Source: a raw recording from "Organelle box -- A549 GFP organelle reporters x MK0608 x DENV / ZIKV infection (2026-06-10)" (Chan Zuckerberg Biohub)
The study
Live A549 human lung adenocarcinoma cells carrying one GFP organelle marker and one mCherry virus reporter are imaged with or without virus, in MK-0608 (an inhibitor of viral genome replication) or DMSO vehicle.

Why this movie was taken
It is one of 16 fields of well D6, Zika virus plus 30 uM MK-0608; the comparisons are Zika with DMSO (C6) and uninfected cells with MK-0608 (01) or DMSO (02). Fields of a well may overlap and are not independent replicates. Top left: GFP-G3BP1, a stress granule marker (maximum projection, perhaps not the full cell depth). Top right: label-free phase, one plane. Bottom left: mCherry pAL17, a ZIKV translocation sensor; from general knowledge, not the record, such sensors are anchored in the endoplasmic reticulum and enter the nucleus once the viral protease cuts them. Bottom right: merge, GFP green, mCherry magenta. Spinning disk; 4 frames, 0, 6, 12 and 18 h after the first; filming began a few hours after virus addition, dose not given. 0.352 µm per pixel. Gamma 0.7, fixed contrast, bright parts can saturate; no bleaching, drift or focus correction. Cells can move, divide or detach unseen between frames.

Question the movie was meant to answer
With Zika virus and MK-0608 present, do the distributions of G3BP1 and the virus sensor, or the cells' appearance, change over 18 h, and in which cells?

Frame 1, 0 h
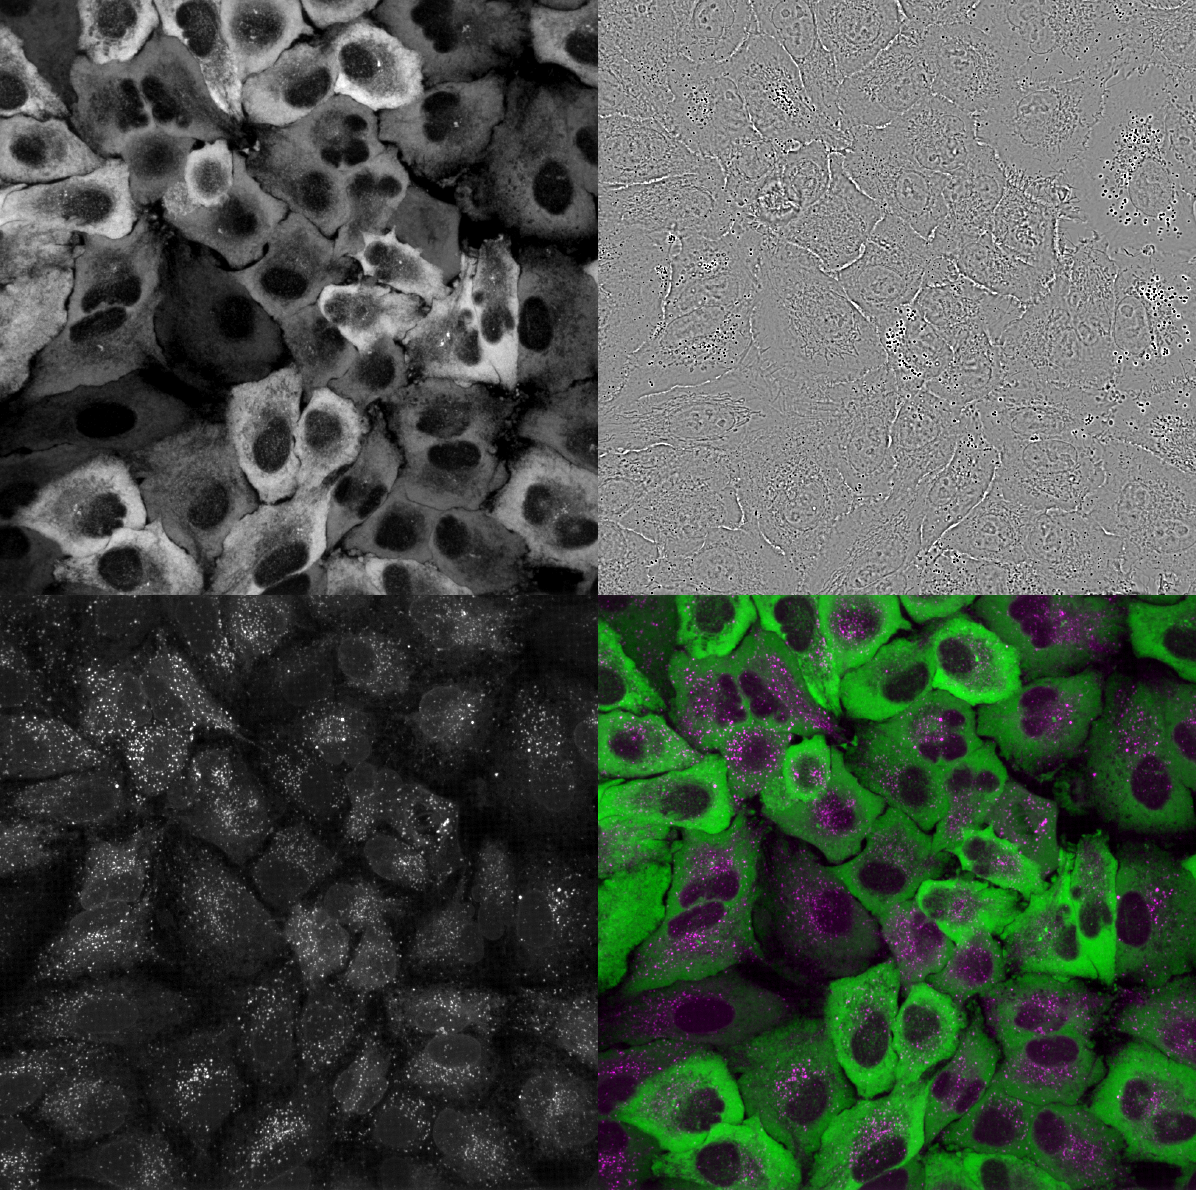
These A549 lung carcinoma cells form a nearly confluent epithelial sheet, challenged a few hours ago with Zika virus in the presence of MK-0608. From other work, Zika's RNA genome is translated at the ER into a polyprotein that the NS2B-NS3 protease helps cut, and replication then multiplies the template. MK-0608, a nucleoside analogue, should block that amplification, leaving too little protease to release much sensor into nuclei. G3BP1 is an RNA-binding protein that condenses with stalled mRNAs into stress granules when translation initiation is shut down; Zika is reported to counteract this.

At this point most cells look unstressed by this marker: G3BP1 is spread through the cytoplasm and largely excluded from nuclei, with only a few small foci in some cells, short of a clear granule response. Its brightness varies widely between neighbours, probably reflecting expression level and cell thickness. The sensor lies mainly in cytoplasmic puncta, often near the nucleus, rather than a clean ER network; these may be lysosomes holding degraded reporter. Some nuclei show a faint haze, but none stands out as strongly filled, so protease activity is not evident. Several cells have lobed or multiple nuclei, and some carry clusters of refractile droplets, possibly lipid. Neither feature identifies infection.

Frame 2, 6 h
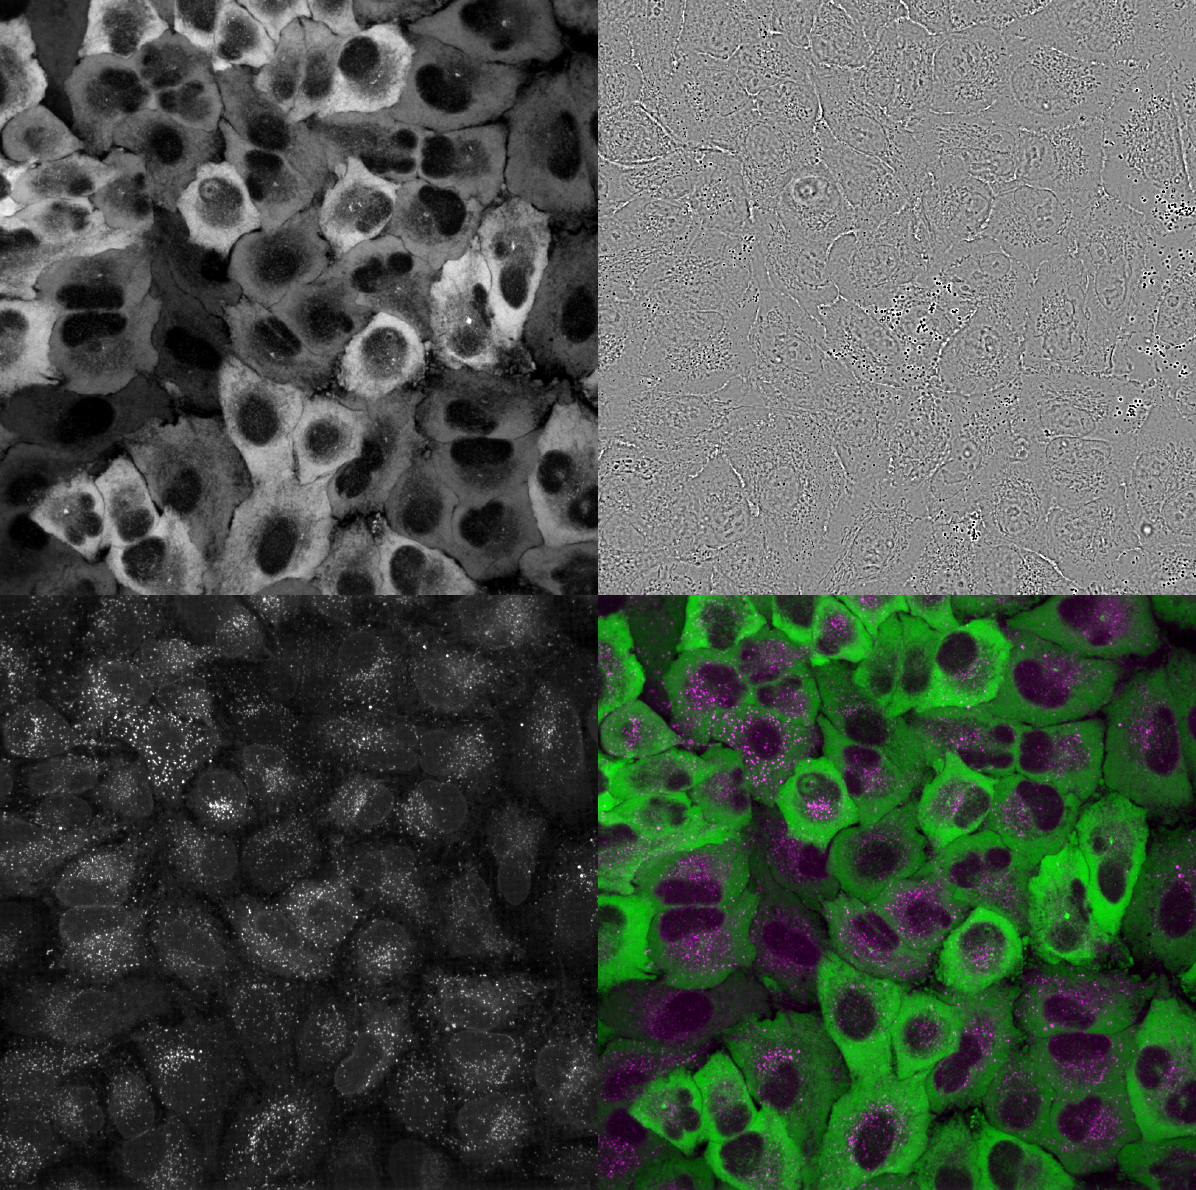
The cells keep remodelling the sheet, with no sign yet of a stress granule response or a successful protease burst. Neighbours have shifted and several gaps between them have narrowed, as motile, still-growing cells would do. A small, rounded G3BP1-rich cell has probably spread, and one bright cell now seems to be two similarly bright neighbours, which suggests an unseen division.

G3BP1 remains diffuse in the cytoplasm. The few compact foci, including the brightest in a right-hand cell that already had some, do not amount to many granules per cell, so translation has probably not collapsed. The sensor is still punctate, clustered beside the nucleus in some cells, and no nucleus fills clearly.

This fits MK-0608 limiting the viral template, though fewer infected cells would look the same. A weak sensor or too early a time point is less likely: in a Zika field with DMSO at 6 h, 15 of 65 measurable nuclei already hold more than 2.2 times the sensor of their surrounding cytoplasm, against none of 60 here, and a few cells there carry G3BP1 granules. With one field compared, the difference is suggestive rather than proof of drug action.

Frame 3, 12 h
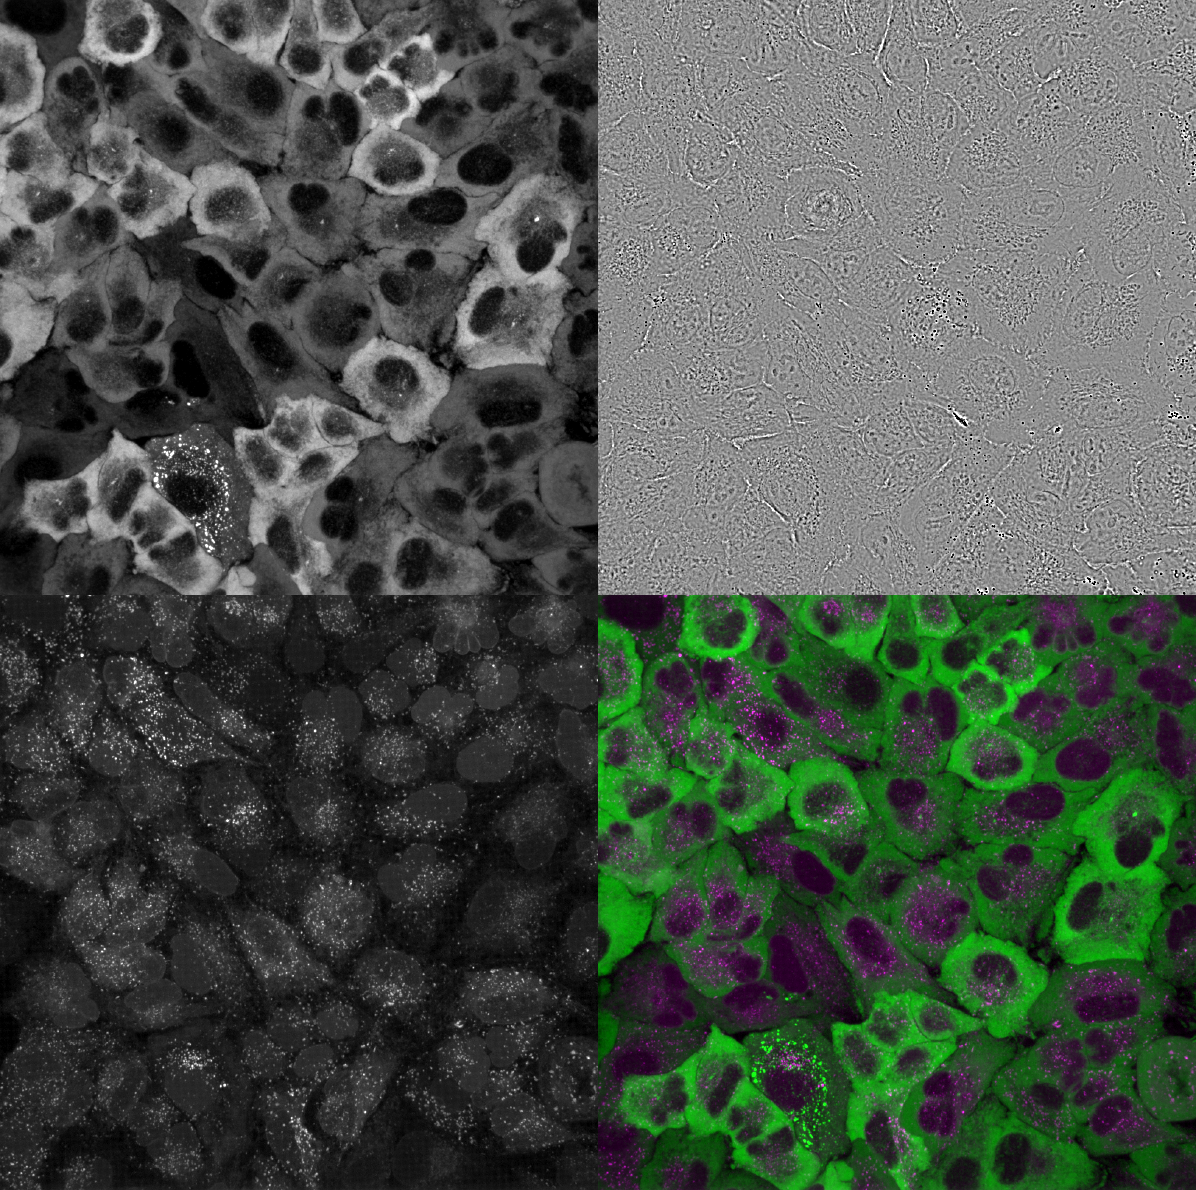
One cell has assembled a strong G3BP1 condensate response, and sensor is beginning to enter nuclei, while most of the sheet keeps G3BP1 diffuse. Toward the lower left, what is probably the same cell had smooth cytoplasmic G3BP1 at 6 h and now carries dozens of bright granules around its nucleus. A dim neighbour has a few small clusters. Such condensation usually means that translation initiation has stalled or mRNA is being degraded. Viral double-stranded RNA could cause this through PKR as classic stress granules, or through RNase L, which in other A549 work yields small G3BP1 bodies [PMC7008361]. Unrelated stress is also possible.

Nuclear sensor is still weak but no longer looks like baseline. In 20 of 73 measurable nuclei it exceeds 1.6 times the surrounding cytoplasm, against 2 of 60 at 6 h and only 4 to 6 per field in uninfected cells at this time. The filling is selective, seen in several lobed nuclei near the top and in large cells at left centre, as expected if viral protease is starting to free the sensor. The granular cell's nucleus is modestly raised too, from about 1.1 to 1.8 times its cytoplasm, so infection is plausible there but unproven.

Elsewhere, a compact group of small G3BP1-rich cells where fewer, larger ones lay suggests unseen divisions. A rounded cell at the right edge with G3BP1 excluded only from an irregular central patch is probably in mitosis, so the sheet still proliferates.

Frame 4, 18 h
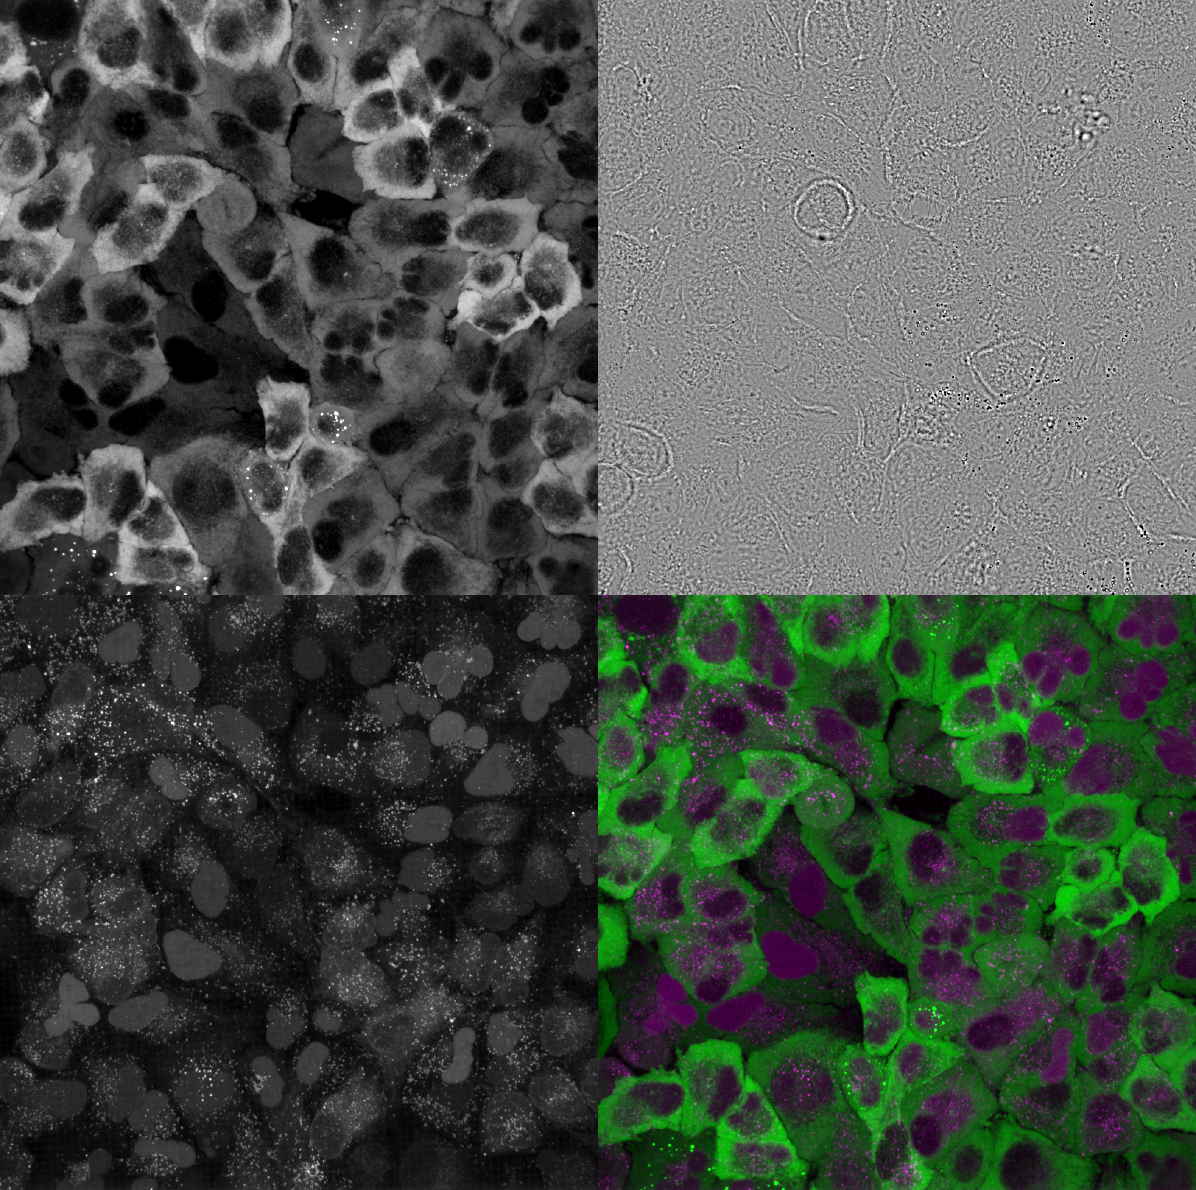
Two responses now spread through the sheet, and they overlap: sensor fills many nuclei whose cells have smooth G3BP1, but the cells with condensates also tend to hold nuclear sensor. Sensor exceeds 2.2 times the surrounding cytoplasm in 24 of 63 measurable nuclei, against 2 of 73 at 12 h. Uninfected fields, with MK-0608 or DMSO, show at most 2 such nuclei at 18 h, so reporter accumulation or the drug alone is an unlikely cause. Zika protease made despite MK-0608 is the best explanation. A Zika field with DMSO has 40 of 55 nuclei filled this strongly, so filling here is weaker and later, consistent with partial suppression. Puncta persist throughout, as they do in uninfected cells.

G3BP1 condensates now occupy several scattered cells. One at the upper right and two neighbours at lower centre have nuclei holding roughly 4 to 6 times the sensor of their cytoplasm; others near the edges are less filled. The uninfected fields show no comparable granular cells. Meanwhile, a cell with smooth G3BP1 sits where the heavily granular cell was, beside the same bright neighbours, its nuclear sensor slightly higher than before. It has probably dissolved its granules and resumed translation, though an unseen replacement is possible. In hepatitis C virus infection, dephosphorylation of eIF2α through GADD34 and PP1 opposes PKR and limits granules [PMC6513825].

Rounded cells that have lost G3BP1's nuclear exclusion are probably in mitosis, so the sheet still proliferates.

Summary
Zika's RNA is translated at the ER into a polyprotein that NS2B-NS3 protease helps process. This protease should also free the sensor to enter nuclei, while MK-0608 should limit the amplification that supplies more protease. G3BP1 condenses with mRNA when translation initiation stalls or RNA is degraded.

At 0 and 6 h, the cells kept G3BP1 diffuse in the cytoplasm, with a few small foci, and held the sensor mainly in cytoplasmic puncta. By 12 h, one lower-left cell had assembled dozens of granules around its nucleus, a dim neighbour had a few clusters, and sensor had begun to enter selected nuclei weakly. By 18 h, several scattered cells carried condensates, most with raised nuclear sensor, while what is probably the original granular cell looked smooth again. Sensor strongly filled 24 of 63 measurable nuclei (over 2.2 times the surrounding cytoplasm), and puncta persisted. Meanwhile, the sheet became more crowded with smaller cells, and rounded cells suggest continuing division, so no widespread death or detachment is evident.

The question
Largely answered for this field. Both distributions change, in overlapping subsets. Sensor enters nuclei from 12 h and clearly at 18 h, mostly in cells whose G3BP1 stays diffuse. Condensates appear in one strongly granular cell at 12 h and several at 18 h; the upper-right and lower-centre ones have clearly filled nuclei. Cells also crowd, and some round up.

Three uninfected fields, two with MK-0608 and one with DMSO, show neither change, so virus is the likely cause of both. A Zika field with DMSO responds earlier and more: 15 of 65 nuclei strongly filled at 6 h, 48 of 68 at 12 h and 40 of 55 at 18 h, with many more granular cells. MK-0608 therefore appears to delay and weaken the response without abolishing it; a second field from the treated well agrees (19 of 59 at 18 h). This is plausible at 30 µM, since half-inhibition of Zika took about 1 to 20 µM depending on the assay in Vero cells [PMC4862633]. Each condition is one well, so dose or density differences between wells remain possible, and no frame measures viral RNA.

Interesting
1. Strong nuclear sensor at 18 h does not mark G3BP1-poor cells. A left-centre group is large and dim, but across 63 nuclei the cytoplasmic G3BP1 level and nuclear enrichment of sensor are unrelated (rank correlation 0.04). Moderate confidence, because some nuclei escaped measurement. Test: stain viral NS3 and double-stranded RNA and compare both signals per cell.

2. The granular cell probably dissolved its condensates between 12 and 18 h, suggesting recovered translation. Moderate confidence, because six-hour gaps hide replacement. Partial suppression of replication might make the stress transient. Test: image every 10 minutes, measure puromycin incorporation, and compare PKR and RNase L knockouts with and without MK-0608.

3. Lobed or multiple nuclei are common from the start, and many fill with sensor at 18 h. They are also common in uninfected cells in DMSO, so neither virus nor drug is needed; failed division or a trait of this line is likelier. High confidence that they exist, low in the cause. Test: count them per well using a DNA label and dense time-lapse.

